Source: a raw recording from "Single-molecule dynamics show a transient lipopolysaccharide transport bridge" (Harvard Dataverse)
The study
The authors label one subunit of the machine (LptA, B, C, D or E) with dye in bacteria, inferred to be live Escherichia coli, and film single molecules by TIRF, which lights only the cell side next to the coverslip. These proteins carry LPS from the inner to the outer membrane.

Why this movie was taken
It is one of several 0.1 s per frame recordings, suited to tracking, of labelled LptA in cells carrying arabinose-inducible LptC(G153R), a mutant with disrupted binding to LptA. This one is induced (file name; concentration unknown); others are uninduced controls. Yellow to white: LptA (tag and dye unknown). Blue: cell bodies from one inverted phase-contrast still taken about 30 s earlier and repeated in every frame, so it cannot show change and may be offset. 150 frames, 0 to 15.2 s, from a 41 s recording; no stimulus during the movie. Spot-rich 30.7 µm crop, 0.080 µm per pixel, smoothed, background subtracted, fixed contrast; brightest objects saturate; no drift or bleach correction. Spots may bleach, blink or leave the lit zone; some may be dye on glass. Brightness and spot counts are not comparable between movies.

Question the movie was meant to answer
How do LptA molecules move when LptC(G153R) is induced, compared with uninduced cells?

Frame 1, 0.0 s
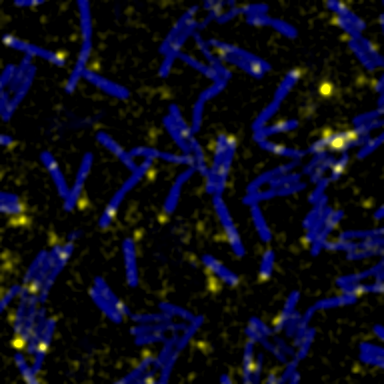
LptA is a soluble periplasmic protein that, in the established model, forms the middle of a protein bridge carrying LPS to the outer membrane. LptB2FG uses ATP to extract LPS from the inner membrane and passes it to LptC, then along LptA to LptD/E, which inserts it into the cell surface. A LptA molecule docked at both ends should barely move. A free one should diffuse through the periplasm fast enough to smear within 0.1 s, so compact spots favour the slower molecules.

Here the cells have been induced to make LptC(G153R), which binds LptA poorly. If it displaces working LptC from LptB2FG, bridges should lose their inner-membrane dock and more LptA should become mobile, although LptA could still hold on to LptD or to other LptA.

At the start, the rod-shaped cells, single or in clusters, carry only a few discrete LptA spots each, and many carry none. Some lie along the cell body and others near a pole, including one close to the end of a long rod in the close-up. These look like slow or bound molecules, but one frame cannot show motion. Spots lying clear of any cell, including a very bright one, are probably dye on glass, though those hugging cell edges could reflect the offset still.

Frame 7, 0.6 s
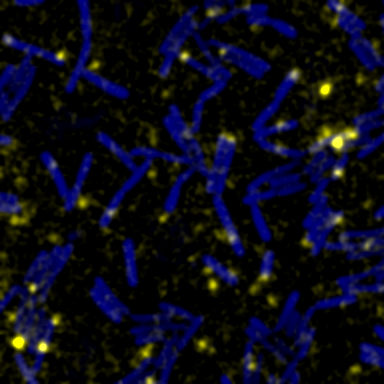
Some LptA signals hold their place for the whole 0.6 s, as docked LptA should, even with LptC(G153R) induced. The spot near the end of the long rod in the close-up stays put, as do those at both ends of the rod at upper left and one at the tip of a bent chain of cells. A freely diffusing periplasmic protein would probably travel a micrometre or more in this time. Their anchor could be LptD, remaining wild-type LptC or other LptA. Stillness alone does not prove docking, however: spots clear of the cells, including the very bright one, are just as still, so some of these could be dye stuck to the glass beneath a cell.

Other signals are brief. A spot at the upper end of the lower-left cluster flickers, lasts to about 0.4 s and is gone by 0.6 s, without a visible path away. One on the paired cells below the top cluster is lost within 0.2 s. Meanwhile, new spots appear at the lower-left cluster's edge and on a thin cell near the top. Release and capture of mobile LptA could explain this, but so could bleaching and blinking.

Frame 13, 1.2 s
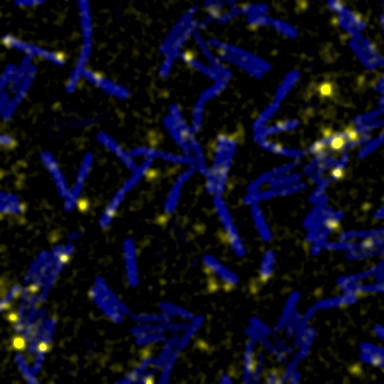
LptA stays start and stop within tenths of a second beside signals that do not move. Spots at both ends of the upper-left rod, and one midway along the lower-left cluster, remain fixed. The molecule at the bent chain's tip dims at 0.8 s and is gone by 0.9 s with no visible path away, so it either bleached or let go.

At the lower-left cluster's outer edge, one LptA spot jumps to full brightness within a frame at 0.9 s and stays, as a single dye switching on or a single molecule arriving would; the spot seen at the opposite edge at 0.6 s is lost by 0.8 s. At the cluster's upper end, a faint signal sharpens over 1.0 to 1.2 s close to where a spot vanished earlier. That could be a new LptA captured at a site such as LptD, or the same dye relighting, which would weaken the release reading.

In the right-hand cluster, LptA moves: its spot shifts about 0.6 µm in small steps between 0.8 and 1.2 s. That is far slower than free periplasmic diffusion and fits LptA riding on something in the inner membrane, although a double peak at 1.0 s leaves room for two molecules.

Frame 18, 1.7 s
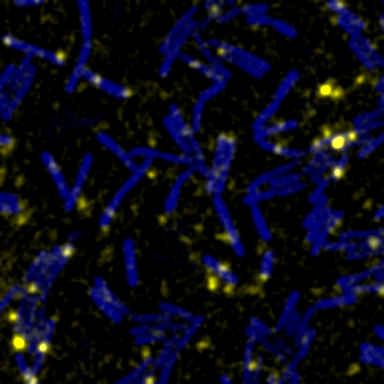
Some LptA molecules move slowly instead of being either fixed or free. The signal that sharpened at the upper end of the lower-left cluster stays visible and shifts about 0.5 µm toward the cell tip by 1.7 s, in small steps. In the right-hand cluster, LptA also keeps creeping and by 1.7 s is about 1 µm from where it was at 0.8 s. Spots elsewhere and at both ends of the upper-left rod hold position, so stage drift is not the cause. This is far slower than expected for free periplasmic LptA. It could mean attachment to something mobile in the inner membrane, such as LptB2FG carrying remaining wild-type LptC, though molecules lighting in turn could mimic parts of the path. It also weakens my suggestion of capture at LptD, since outer-membrane proteins have been found immobile (PMC11912417).

Elsewhere, the spot beside the V-shaped pair drops sharply by 1.3 s, but a weaker signal persists there, as if one of several dyes bleached or blinked. LptA near the lower end of the branched rod dims to about half at 1.5 to 1.6 s and is already recovering in place, so it flickered and was not released.

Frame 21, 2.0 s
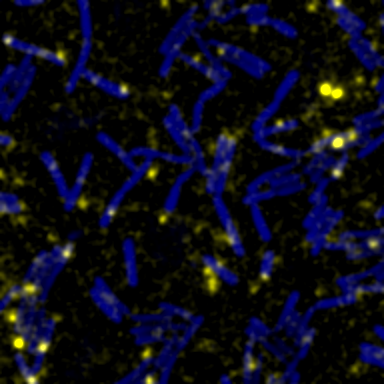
Two brief LptA signals show up in the side-by-side pair of rods at mid-field, near where LptA was already visible before 1.7 s. One sharpens at 1.8 s, a second stands out beside it at 1.9 s, and neither is distinct at 2.0 s. Mobile LptA crossing the lit side of the cell, or held LptA that let go and blurred out within a frame, would each look like this, and weak docking is expected if LptC(G153R) competes. But an off-cell spot beside the very bright one, dark at 1.4 s, is still brightening to 1.9 s. If that is dye on glass, fluorescence alone can produce such switching, so appearance or loss by itself cannot be read as binding or release.

The slow LptA in the lower-left cluster now stays near the cell tip, as expected if a membrane-linked molecule has reached the pole, though it may simply have paused. On the upper-left rod, both end signals persist while a diffuse streak appears between them at 2.0 s, possibly mobile LptA, though one frame cannot establish that.

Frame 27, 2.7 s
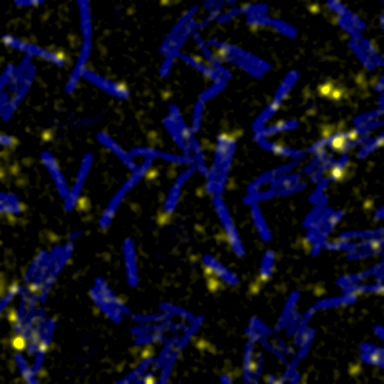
The slow LptA in the lower-left cluster now looks held, then ends its stay abruptly. After a small shift back from the cell tip it stays almost in place from 2.1 to 2.4 s, flickers, is brightest at 2.4 s, has lost over half its signal by 2.6 s and is nearly gone at 2.7 s. Such a sharp end suggests one or very few dyes. Bleaching or release into fast periplasmic diffusion would look the same. A pause after movement could mean a membrane-linked LptA reaching a partner, such as LptD, but confinement at the pole would also do.

LptA near the lower end of the branched rod is fully bright again at the same site from 2.0 to 2.6 s and dips at 2.7 s. A signal that weakens for a frame or two and returns in place favours a held molecule with a flickering dye over repeated departure and rebinding.

Both end signals on the upper-left rod persist, while the streak between them is gone, too brief to establish motion.

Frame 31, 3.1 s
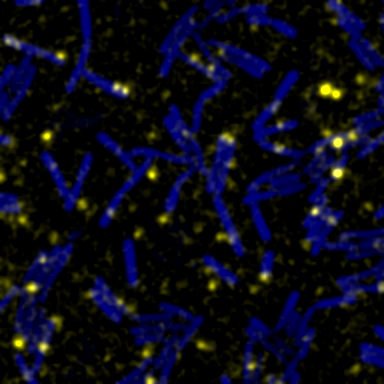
The LptA near the lower end of the branched rod is bright again at 2.8 s and holds through 3.1 s, so its dip at 2.7 s lasted a single frame. Recovery that fast in exactly the same place makes a held LptA with a blinking dye more likely than release and replacement.

In the lower-left cluster, LptA midway along the cells strengthens without moving, while a spot nearer the upper end appears at 2.8 s and stays nearly in place. A spot along the outer edge, lit since 0.9 s, drops out within one frame by 2.8 to 2.9 s, as a single dye would on bleaching. Gains and losses therefore coexist, with no net release evident.

Near the tip of the rod branching from the upper-left chain, LptA seen there since about 1.8 s elongates at 3.0 s and resolves into two about 0.7 µm apart, probably two slow LptA molecules, one moving or newly lit. In the right-hand cluster, a spot appears about 1.5 µm from an existing one at 3.1 s; the first persists more weakly, arguing against a simple hop.

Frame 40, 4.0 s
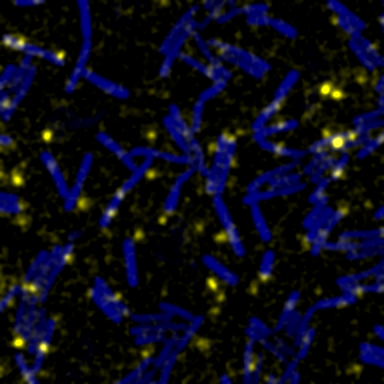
A bright new LptA signal appears on the upper-left rod about 1 µm inside the cell from its upper-end spot: it is faint at 3.1 s, strongest from 3.3 to 3.5 s and still there at 4.0 s, wandering only a few tenths of a micrometre. A free periplasmic protein would not stay so compact, so it is probably docked or membrane-linked, although a held dye switching on would look alike. Both end signals on that rod persist.

Slow LptA movement shows up again in the right-hand cluster. The existing spot there shifts about 0.6 µm over 3.1 to 3.5 s, splits into two peaks at 3.6 to 3.7 s and is gone by 3.9 s. That fits attachment to an inner-membrane partner, though the two peaks mean neighbouring molecules may contribute. The newer spot beside it is already gone by 3.3 s.

Other LptA molecules make short stays. A site in the top cluster is bright from 2.9 to 3.6 s, then drops within a frame to a weak signal, and the pair near the branching rod's tip is gone by 3.4 s. Midway along the lower-left cluster, LptA halves at 3.3 s but does not vanish; by 3.7 s a second bright signal sits beside it. Its earlier strengthening was therefore probably a neighbour overlapping it.

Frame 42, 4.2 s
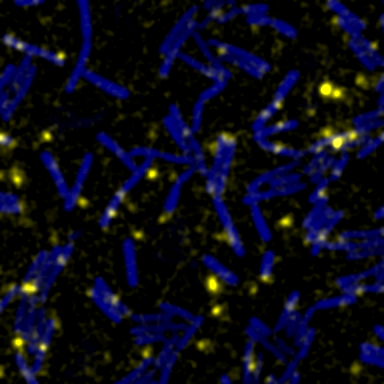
LptA keeps its mixed behaviour, and a third candidate for slow movement appears at the upper end of the lower-left cluster. A signal there shifts about 0.6 µm inward from the cell tip over 0.2 s, dimming as it goes. LptA midway along the same cluster brightens without moving, so drift is unlikely. A membrane-linked LptA exploring the cell could do this, since reaching a pole need not mean capture. With only three positions, however, two dyes switching could mimic the path.

In the right-hand cluster, a bright LptA spot drops sharply within one frame, leaving a weak signal in place. A site about 2 µm away strengthens by 4.2 s, but it was already faintly lit, so this is not a clear hop. Bleaching or release could explain the drop. A bright spot also appears abruptly off the cells at 4.2 s, again showing that switching on alone is not capture. LptA at the lower end of the upper-left rod remains held.

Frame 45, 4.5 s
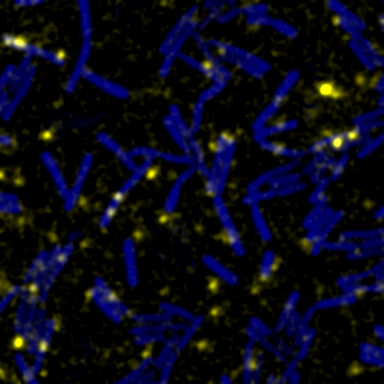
LptA is mostly held over this interval, and signals change more in brightness than in position. On the branched rod, two LptA signals now sit about 1.3 µm apart. The lower, at the previously blinking site, stays lit, while the upper strengthens by 4.5 s with only a slight shift. A freely diffusing protein would not stay this compact, so both are probably docked or membrane-linked.

Midway along the lower-left cluster, an elongated, saturated signal drops by 4.3 s to a weaker, compact one at one end of its former extent. This suggests at least two nearby LptA molecules, one of which bleached, blinked or let go. The candidate slow mover near that cluster's upper end dims at 4.3 s, then recovers in the same place by 4.5 s. It has therefore stopped, or its apparent path came from dyes switching.

LptA near the upper end of the upper-left rod brightens progressively, while the lower-end signal holds. These gains could be captures, but off-cell spots switch similarly.

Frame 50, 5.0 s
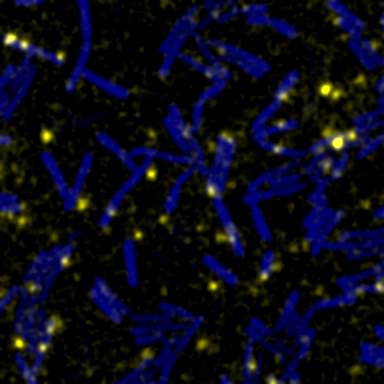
LptA near the upper end of the upper-left rod now resolves into at least two molecules that had overlapped in one elongated signal. They separate from 4.6 s: one shifts toward the cell end and the other creeps inward, so by 5.0 s two compact spots sit roughly 1.1 µm apart while lower-end LptA stays put. Slow, opposite shifts in one cell cannot be drift and fit membrane-linked LptA, though switching among closely packed dyes remains possible.

The bent chain gives a second case: on its long arm LptA brightens from 4.7 s and shifts slightly toward the tip, remaining within the cell body.

The candidate slow mover at the lower-left cluster's upper end dims at 4.7 s, then is sharp from 4.8 s at nearly the same site. It now behaves as held LptA with a blinking dye, or as a reused site. On the branched rod, the upper LptA fades by 4.7 s while the lower one persists. On the short paired rods below, one signal is lost by 4.6 s, and another shifts about half a micrometre before fading by 4.8 s. Release from weak docking would fit, but so would bleaching. New brightening along the lower-left cluster's edge means there is still no clear net loss.

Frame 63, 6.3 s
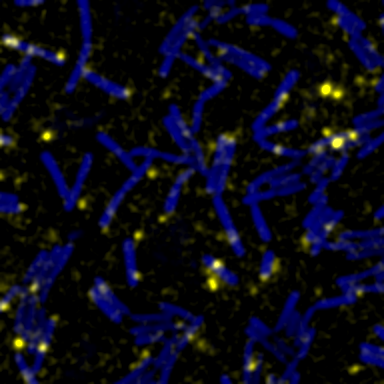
LptA moves slowly along the upper-left rod while other molecules return to fixed sites. The inner molecule weakens from 5.1 s but can be followed faintly inward and is clear again at 5.6 s, about 0.7 µm beyond its position at 5.0 s, so the creep I suggested is supported, with dye switching still possible. The outer molecule merges with the upper-end signal, which is brightest at 5.1 to 5.3 s and then drops back to its usual level, as if one added dye bleached or one LptA left. On the bent chain, LptA on the long arm is bright to 5.5 s, then weakens.

LptA at the lower end of the upper-left rod and midway along the lower-left cluster stays put throughout. The branched rod's lower site is brightest at 5.5 s, dips at 5.7 to 5.8 s and recovers in place by 5.9 s. Near one end of the isolated short rod, a spot lit at 5.7 s vanishes by 6.0 s, then returns by 6.3 s.

Other stays begin or end. LptA at the tip of the rod branching from the upper-left chain is lit from 5.6 s and weaker by 6.3 s. The former slow-mover candidate in the lower-left cluster dims at 5.4 s and is gone by 5.7 s, without a visible path. On the small rod at lower centre, a signal shifts about half a micrometre onto the cell by 6.3 s, possibly slow LptA, although an off-cell spot beside it also brightens.

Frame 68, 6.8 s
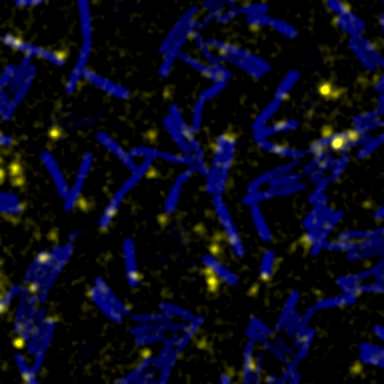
LptA goes on using fixed sites, with modest movement only on the upper-left rod. There a signal beside the upper-end spot, first clear at 6.3 s, shifts about 0.4 µm inward by 6.8 s while lower-end LptA stays put, as a slow membrane-linked molecule might. On the branched rod, the lower site is nearly dark at 6.4 to 6.5 s and relights in place from 6.6 s. At the lower end of the isolated short rod, LptA fades out by 6.6 s and is back by 6.7 s. A held molecule with a blinking dye explains both most simply, though re-docking at one LptD is possible.

At the upper end of the lower-left cluster, LptA brightens over 6.6 to 6.8 s without moving, a possible capture. Stays end without a path at the tip of the rod branching from the upper-left chain and at one lower site in the lower-left cluster, lit since the start and gone within two frames at 6.6 s.

The off-cell spot above the V-shaped pair shifts about 0.6 µm, showing two lobes at 6.6 s, as if neighbouring dyes switched. Some apparent steps inside cells could arise the same way. On the small lower-centre rod, the suspected slow LptA fades without extending its path, so that reading gains no support.

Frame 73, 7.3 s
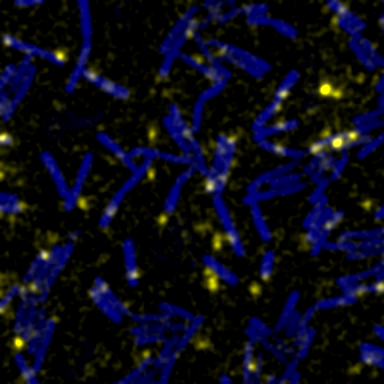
LptA still uses a few fixed sites, and the possible capture I reported at the upper end of the lower-left cluster now looks more like a blinking or reused site. That signal dims at 7.0 s, is nearly absent at 7.1 s and is bright again by 7.3 s in almost the same place. LptA on the branched rod and at the lower end of the isolated short rod flickers without moving.

On the upper-left rod, the inner signal is lost by 7.1 s, while LptA at both ends stays. The rod branching from the upper-left chain lights near its base and tip at 7.1 s, then near its base and mid-cell at 7.3 s. Slow LptA could have travelled that roughly 1 µm, but switching between two dyes is equally possible.

LptA also appears abruptly at the lower end of the mid-field pair at 7.3 s, possibly a capture. In the same frame, a long-steady off-cell spot disappears, showing that abrupt loss does not require undocking.

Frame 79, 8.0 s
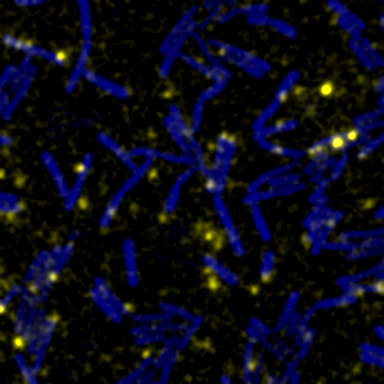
LptA gives its clearest new stay on the V-shaped pair, where a compact spot switches fully on within one frame on one arm at 7.5 s and holds there to 8.0 s. LptA at the lower end of the mid-field pair also stays about 0.6 s before weakening. Both fit capture at a docking site, though a held dye switching on would look alike.

On the upper-left rod, LptA is mobile again: two signals light between the ends by 7.5 s and shift by several tenths of a micrometre to 8.0 s, while the end spots hold. At the upper end of the lower-left cluster, LptA is lost by 7.7 s as another spot becomes clear about 1.6 µm further in, then holds. Release, fast periplasmic diffusion and re-docking could cover that distance, but no path is visible, so independent switching is equally possible.

Signals at the isolated short rod's lower end and on the rod branching from the upper-left chain are gone by 7.8 s. The latter's mid-cell LptA ended in place, so slow travel there gains no support. LptA on the branched rod remains held, while an off-cell spot switches off by 7.7 s.

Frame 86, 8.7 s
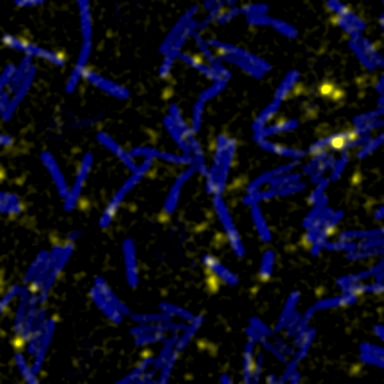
LptA's longer stays are ending while others begin, so turnover at fixed positions continues without clear net loss. On the V-shaped pair, the compact spot on one arm holds to 8.3 s, a bright stay of roughly 0.8 s, then falls within a frame to about a third of its brightness and stays there in place. Nothing was lit at that point before 7.5 s, so the drop is not a clean departure: a second dye or a dimmed dye remains held. At the mid-field pair's lower end, LptA recovers to full brightness by 8.2 s, so the weakening I reported was only a dip. It then dims with a shift under half a micrometre and is largely lost by 8.6 s. Weak docking could explain that ending, as could bleaching.

On the small lower-centre rod, LptA appears at one end from 8.1 s and stays through 8.7 s, possibly a capture. In the right-hand cluster, a site goes dark by 8.2 s and relights nearby at 8.5 s, suggesting blinking or reuse. LptA on the branched rod stays held. The off-cell spot beside the very bright one also relights, so blinking remains a serious alternative.

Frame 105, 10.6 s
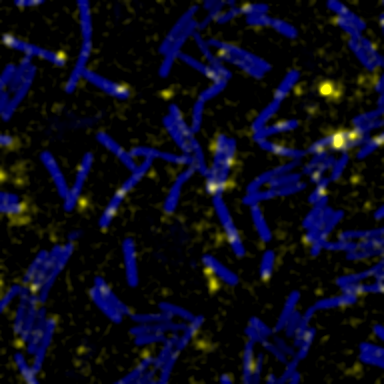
LptA keeps relighting at sites it occupied before, so blinking or reused docking sites explain more of this interval than lasting release. At the lower end of the mid-field pair, LptA is bright again at 9.3 s, mostly weak at 9.6 to 10.0 s, then bright at 10.3 to 10.6 s. Its loss at 8.6 s is therefore weaker evidence of undocking than I suggested. In the lower-left cluster, the site lit around 7.7 to 8.0 s is occupied again from 8.8 to 9.7 s, beside the steady mid-cluster LptA.

In the narrow part of the right-hand cluster, LptA is compact from 9.2 s and stays nearly in place to 10.6 s, a stay of more than a second. Docking there, perhaps on LptD or remaining wild-type LptC, is plausible. A nearby spot lower in that cluster is lost by 9.0 s without a visible path.

The possible capture on the small lower-centre rod ends by 9.2 s, while the tip of the rod branching from the upper-left chain relights by 10.3 s, and a new LptA spot appears higher in the mid-field pair at 10.2 s. LptA at both ends of the upper-left rod remains held.

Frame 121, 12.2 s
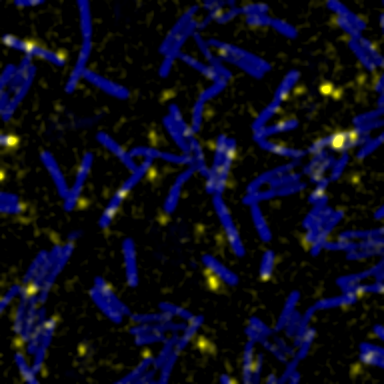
LptA starts a new stay on the upper-left rod, where a compact spot appears part-way along the cell by 11.7 s and remains within about 0.3 µm to 12.2 s, while LptA at both ends holds. A freely diffusing periplasmic protein would smear, so this molecule is probably docked or membrane-linked, although a held dye switching on would look similar.

On the branched rod, two LptA sites fall out of step: the upper dims while the lower is bright at 11.4 s, both are weak by 11.7 s, and both are bright again at 12.2 s in almost the same places. Blinking held molecules explain this most simply, with repeated docking possible.

In the lower-left cluster, one LptA site persists while a second signal shifts about 0.7 µm between 11.0 and 11.9 s, generally toward it; by 12.1 to 12.2 s a bright signal overlaps the held one. A slow membrane-linked LptA arriving beside held LptA would look like this, although neighbours lighting in turn remain possible. At the mid-field pair's lower end, LptA fades by 10.9 s without a visible path, while the spot higher in that pair persists, moving only a few tenths of a micrometre. Weak docking or bleaching could end the first stay.

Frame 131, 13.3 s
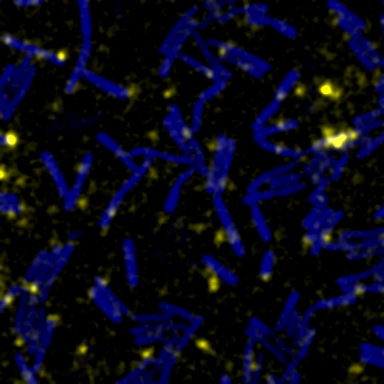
LptA gives the best slow-movement candidate in a while on the upper-left rod, where the molecule I called held has moved. Its signal shifts about 0.6 µm along the cell between 12.2 and 12.4 s, stays nearly in place to 12.8 s, then creeps on, dims and elongates, leaving only a faint smear by 13.3 s. LptA at the rod's lower end stays put, so drift is not the cause. This fits a membrane-linked LptA better than firm docking at an outer-membrane LptD. The final blur could be release into the periplasm or bleaching, and two dyes switching could still mimic the first shift.

On the branched rod, the upper site weakens by 12.5 s, is bright again at 13.0 s and gone by 13.3 s, while lower LptA remains. A bright signal at the tip of the cell cut by the field edge also drops by 12.4 s and relights in place at 13.0 s, suggesting blinking. At the tip of the rod branching from the upper-left chain, LptA appears again from 13.0 s.

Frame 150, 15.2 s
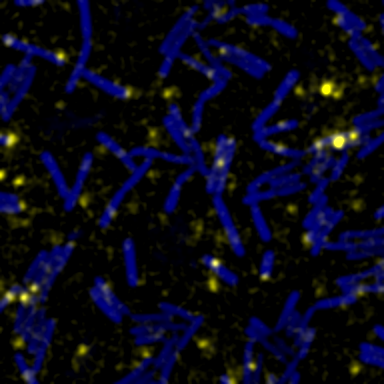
LptA still returns to established sites as recording ends. On the branched rod, the lower site roughly doubles from 13.4 s, stays very bright to 14.1 s, falls below its usual level at 14.3 s, relights at 14.6 to 14.8 s and is faint at 15.2 s, all without moving. A second dye at one held site, with blinking, fits best; repeat docking is possible. LptA at the tip of the rod branching from the upper-left chain drops out, then relights from 14.3 s. At the lower-left cluster's upper end, LptA makes a stay of about half a second around 14.3 s.

Midway along the lower-left cluster, a second signal appears beside the held LptA at 13.6 s and ends about 1 µm from it at 15.2 s, after blending in between. Slow membrane-linked movement or switching among neighbours could produce this. The slow candidate on the upper-left rod does not reappear, while LptA holds at both ends.

Across the recording, LptA in cells is a mixture of still and slowly moving molecules. Among signals followed for 0.6 s or more, 53 of 139 over cells wandered beyond localisation error, against 7 of 118 off cells, so slow movement is a genuine property of LptA in cells. Whether LptC(G153R) shortens stays or frees LptA needs matched tracking of uninduced cells.

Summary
LPS is extracted from the inner membrane by LptB2FG, then passed through LptC and a LptA bridge to LptD/E in the outer membrane. LptA docked in that bridge should stay still; free LptA should blur within one 0.1 s frame. LptC(G153R) binds LptA poorly, so it could deprive bridges of their inner-membrane dock.

Visible LptA was a mixture of still and slowly moving molecules. Signals at both ends of the upper-left rod held the same places from 0.0 to 15.2 s, as did some on the bent chain and the branched rod's lower site, which dipped and brightened without moving (2.7 s, 6.4 to 6.6 s, 13.4 to 14.1 s). Yet half of the 28 sites lit for at least two thirds of the recording lay off cells, so persistent stillness alone is not evidence of docking. Movement was different: among signals followed for 0.6 s or longer, 53 of 139 over cells wandered beyond localisation error, against 7 of 118 off cells. Examples are the upper-left rod (4.6 to 5.7 s; about 1.1 µm over 12.0 to 13.1 s), the right-hand cluster (0.8 to 1.9 s, 2.8 to 3.9 s) and the bent chain's long arm (3.9 to 5.5 s). Other stays were brief, as on the V-shaped pair (7.5 to 8.3 s, leaving a weak signal in place). There was no clear net loss of signals.

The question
Partly. With LptC(G153R) induced, LptA in these cells shows long-held signals (0.0 to 15.2 s), brief stays and a substantial slow-moving class largely confined to cells (12.0 to 13.1 s). Induction therefore did not eliminate compact, slow or stationary LptA, though an unknown share of the still signals may be dye on glass. Two uninduced recordings of the same dataset also contain both still and moving signals (with the same tracking, 23 of 75 and 35 of 127 on-cell signals wandered), but labelling density and crowding differ and chance linking is high there, so this does not show an effect of induction. Fast LptA would blur below detection, and LptA that lacks a dock can also be degraded (shown for LptC or LptD depletion, PMC8727689). Bleaching and blinking mimic release and rebinding, and off-cell spots switch too (1.4 to 1.9 s, 7.3 s). Dwell times from matched controls and faster imaging are needed.

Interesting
1. Some LptA probably travels on an inner-membrane partner. Displacements of the moving class grow with time at roughly 0.05 to 0.1 µm²/s, within the range reported for inner-membrane proteins (0.05 to 0.4 µm²/s for a model helix, about 0.13 for TatA; PMC4276291) and well below a free soluble protein, while outer-membrane proteins are immobile (PMC11912417). If LptC(G153R) breaks the LptC link, the carriers may be remaining wild-type LptC complexes or LptA bound elsewhere. Movement is fairly certain, the carrier is not: selecting movers biases the estimate and neighbours can switch. Test: sparser labelling and two-colour tracking with LptB or LptC.

2. LptA relit at the same sites (mid-field pair, 8.6 to 9.3 s; lower-left cluster, 7.7 to 8.0 then 8.8 to 9.7 s). Recurring docking would suggest an outer-membrane anchor, such as LptD, that outlasts individual bridges. Recurrence is certain, docking is not; off-cell sites recur too, so blinking is simpler. Test: compare dark times with immobilized dye and across labelling densities.

3. LptA was held for the whole recording at both ends of the upper-left rod. These signals neither bleached away nor lost a clear step, which suggests several dyes at one place and not a single LptA. LptD islands appear randomly distributed (PMC11912417), so a special polar anchor is not expected. Low confidence: few cells, an offset still, and equally steady off-cell spots. Test: co-image LptD and map LptA positions across many cells.

